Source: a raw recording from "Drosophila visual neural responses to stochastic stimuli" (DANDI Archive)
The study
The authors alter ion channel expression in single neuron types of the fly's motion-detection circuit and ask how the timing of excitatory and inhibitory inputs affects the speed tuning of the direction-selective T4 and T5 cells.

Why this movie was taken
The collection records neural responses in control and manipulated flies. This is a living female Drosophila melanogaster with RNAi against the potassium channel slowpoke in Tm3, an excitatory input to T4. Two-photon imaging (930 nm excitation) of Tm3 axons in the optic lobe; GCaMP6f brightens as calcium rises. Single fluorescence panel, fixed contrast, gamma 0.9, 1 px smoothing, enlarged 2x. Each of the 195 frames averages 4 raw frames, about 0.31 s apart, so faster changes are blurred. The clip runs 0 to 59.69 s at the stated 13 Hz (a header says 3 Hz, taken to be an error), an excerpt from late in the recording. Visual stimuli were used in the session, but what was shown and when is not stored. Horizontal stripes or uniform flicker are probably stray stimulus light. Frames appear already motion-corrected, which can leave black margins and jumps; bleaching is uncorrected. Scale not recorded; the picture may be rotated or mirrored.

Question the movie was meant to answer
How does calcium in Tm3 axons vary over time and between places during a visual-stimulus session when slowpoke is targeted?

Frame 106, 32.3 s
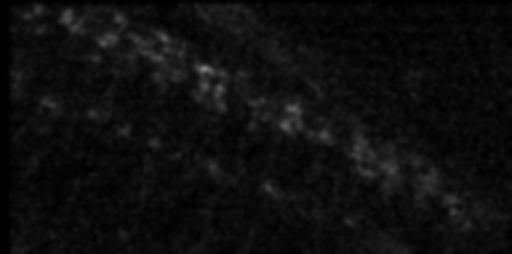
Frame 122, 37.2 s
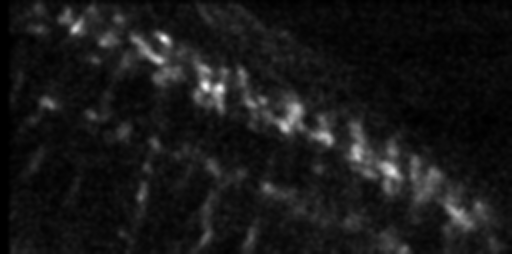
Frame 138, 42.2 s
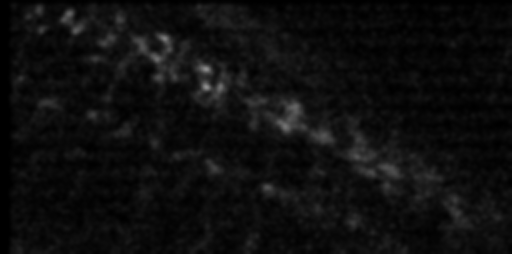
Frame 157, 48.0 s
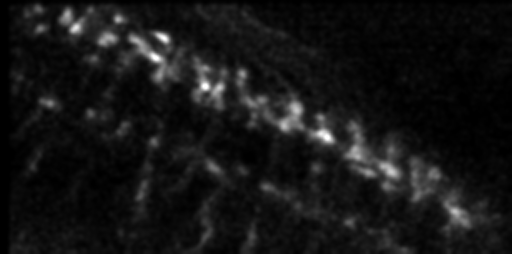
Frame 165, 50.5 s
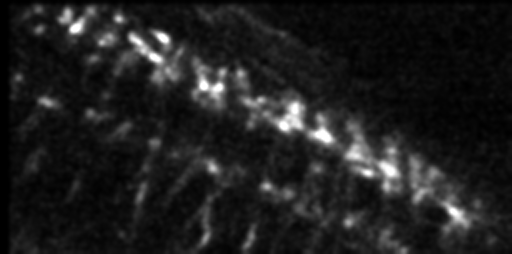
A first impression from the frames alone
Two boutons hold calcium while the screen is steadily lit and lose it when the light goes out, unlike their transient neighbours. Seen in frames: in the lit low phase (32.3 to 36.3 s, clear at 35.7 s) these boutons outshine neighbours that have nearly faded. After the light step at 51.7 s they fade slowly and stand out at 52.6 and 53.2 s, when neighbours are almost gone. The upper-middle one barely joins most surges and dims with the stray light at 47.4 s. Both lose their excess within about a second of the haze collapsing at 53.8 s, while nearby terminals stay in place. Established knowledge: Tm3 calcium is reported as transient to light increases. Inference: they may belong to another labelled cell type, or be Tm3 compartments with tonic drive, slower clearance or lower BK loss under uneven RNAi. Disappearance in the dark argues against extra indicator alone. A luminance-holding element inside a transient population is not explained by the background.

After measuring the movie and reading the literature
One terminal stays bright while light is steady
In each of two flies where it could be checked, one tiny terminal among about 36 kept a high calcium signal for as long as the screen was steadily lit and lost it when the screen went dark or dim, while nearly all its neighbours responded only briefly.

What cannot be tested comes first: there is no cell identity, second colour or control movie with a dark-to-lit step, so neither the cell type nor any role of slowpoke is shown. The claim about an edge position came out against: depth does not predict the effect (p = 0.054 and 0.87).

What is seen is narrow and firm. Most terminals here behave as expected of Tm3: calcium surges in changing light and sinks between episodes. Bouton A does not. After haze subtraction it sits at 798 units in steadily lit low phases, 914 in surges and 140 in final darkness: its lit plateau is 85% of its surge above dark, against 5-23% in ten neighbours. The local excess recurs in five of five lit phases (693-810) and almost vanishes in the dark (73). A is then dimmer than two adjacent boutons, so it is not just richer in indicator. After the one light step it still keeps 54% of its peak at the last lit frame, five neighbours 2-10%; four frames later it keeps 2%.

With boutons picked without using the lit-dark contrast, 1 of 36 passes both size and ratio tests in both halves of the data. The reader's second bouton, B, is a mixture: a real lit excess (397-482 against 172 in darkness), but strong surges (ratio 0.30), and it is not separated in the unbiased list.

The second fly that could be tested, also slowpoke RNAi, gives 1 of 37: its bouton rises from 345 in a dim period to 869 in steady light. A second bouton there passes in one half only. The fast following of stray light seen in A did not repeat.

Averaging four raw frames hides fast events but cannot build a plateau lasting seconds. Phase-mean shifts are at most 0.4 pixel and clipping is negligible. Smoothing may leak neighbours' surges into A and B. A small focal change at light-off is not fully excluded.

The cause is inferred. Sparse co-labelling of an ON cell with a plateau is the leading idea (about 42%): C2, C3 and Mi1 are reported with a transient then a plateau ending at light-off (PMC13211874). Sustained Tm3 terminals are nearly as likely (32%); uneven RNAi is a weaker option. The source paper could not be opened. What is left as new is only the rare lit-holding terminal inside a Tm3 recording. Sparse labelling in control flies with a logged dark-to-lit step would decide.

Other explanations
1) Tm3 cells or compartments with unusually sustained drive, unrelated to RNAi: about 32%. For: transient responses in B and in the second fly's bouton; intermediate ratios 0.38-0.49. Against: A stands far from the rest (z 11.3 of 45) about 8 px from adapting boutons.
2) Uneven loss of slowpoke in Tm3: about 10%. For: both positive flies carry this RNAi. Against: no testable control; nothing here ties it to slowpoke.
3) Receptive field at a screen edge or otherwise different local stimulus: about 10%. For: the stimulus is not stored. Against: neighbours in the same steady light adapt.
4) Artefact (stray light, drift, focus, bleaching, clipping, processing): about 6%. Against: point-like excess after local subtraction, five repeats, split-half stability, sub-pixel shifts. For: a small axial (z) shift at light-off cannot be excluded without a reference channel, though nearby boutons stayed in place.
Processing: 4-frame averaging blurs events under 0.31 s but cannot create a plateau lasting seconds or a darkness loss; 1-px smoothing mixes close neighbours, which can add surges to A and B; source motion correction is unseen; the 60 s excerpt gives one light-off event and cannot show how A behaves in the rest of the recording.

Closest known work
Nearest: PMC13211874 (opened in passages). C2, C3 and Mi1 show a calcium transient then a sustained plateau at light-on, back to baseline at light-off; C2 arborises in M1, M5, M8 and M10. Same: response shape. Differs: identified cells under their own drivers. Left as new: only that about 1 in 36 terminals within a Tm3-labelled recording behaves this way, in two slowpoke-RNAi flies.
PMC8967382 (opened in passages): L1 has a transient plus sustained luminance component, L3 is sustained; both opposite in sign.
PMC8891015 (opened in passages): Tm3, Mi1, Mi4 and C3 voltages correlate positively with luminance; nothing found in the passages on variation between Tm3 terminals.
PMC5435463 (opened in passages): CT1 and TmY15 arborise in M10; anatomy only.
PMC11450186 (opened in passages): luminance gain control; Dm12 follows sustained L3.

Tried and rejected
Confinement to the fibre-facing edge: not supported (Spearman p = 0.054 and 0.87; top-5 p = 0.15 and 0.085); dropped as a claim.
Four lit-holding boutons in the second fly: narrowed to one, since only (28,92) passes both halves.
Fast luminance following: A follows stray light after the population is regressed out (t 3.7 and 5.5), but the four candidate boutons in the second fly do not (t -3.2 to 2.0), and A's partial correlation (0.46) is matched or exceeded by other pixels. Not claimed.
Linear stray-light model: predicts A at 367 in the dark, observed 140.
A and B from one source: residual correlation 0.42 (null 95% 0.17), but an unrelated bouton gives 0.40.
Raw low/surge ratio without a dark period: soma, shafts and noisy pixels also score near 1; not specific, and high scorers in controls (e.g. 0.93) therefore cannot be counted for or against.

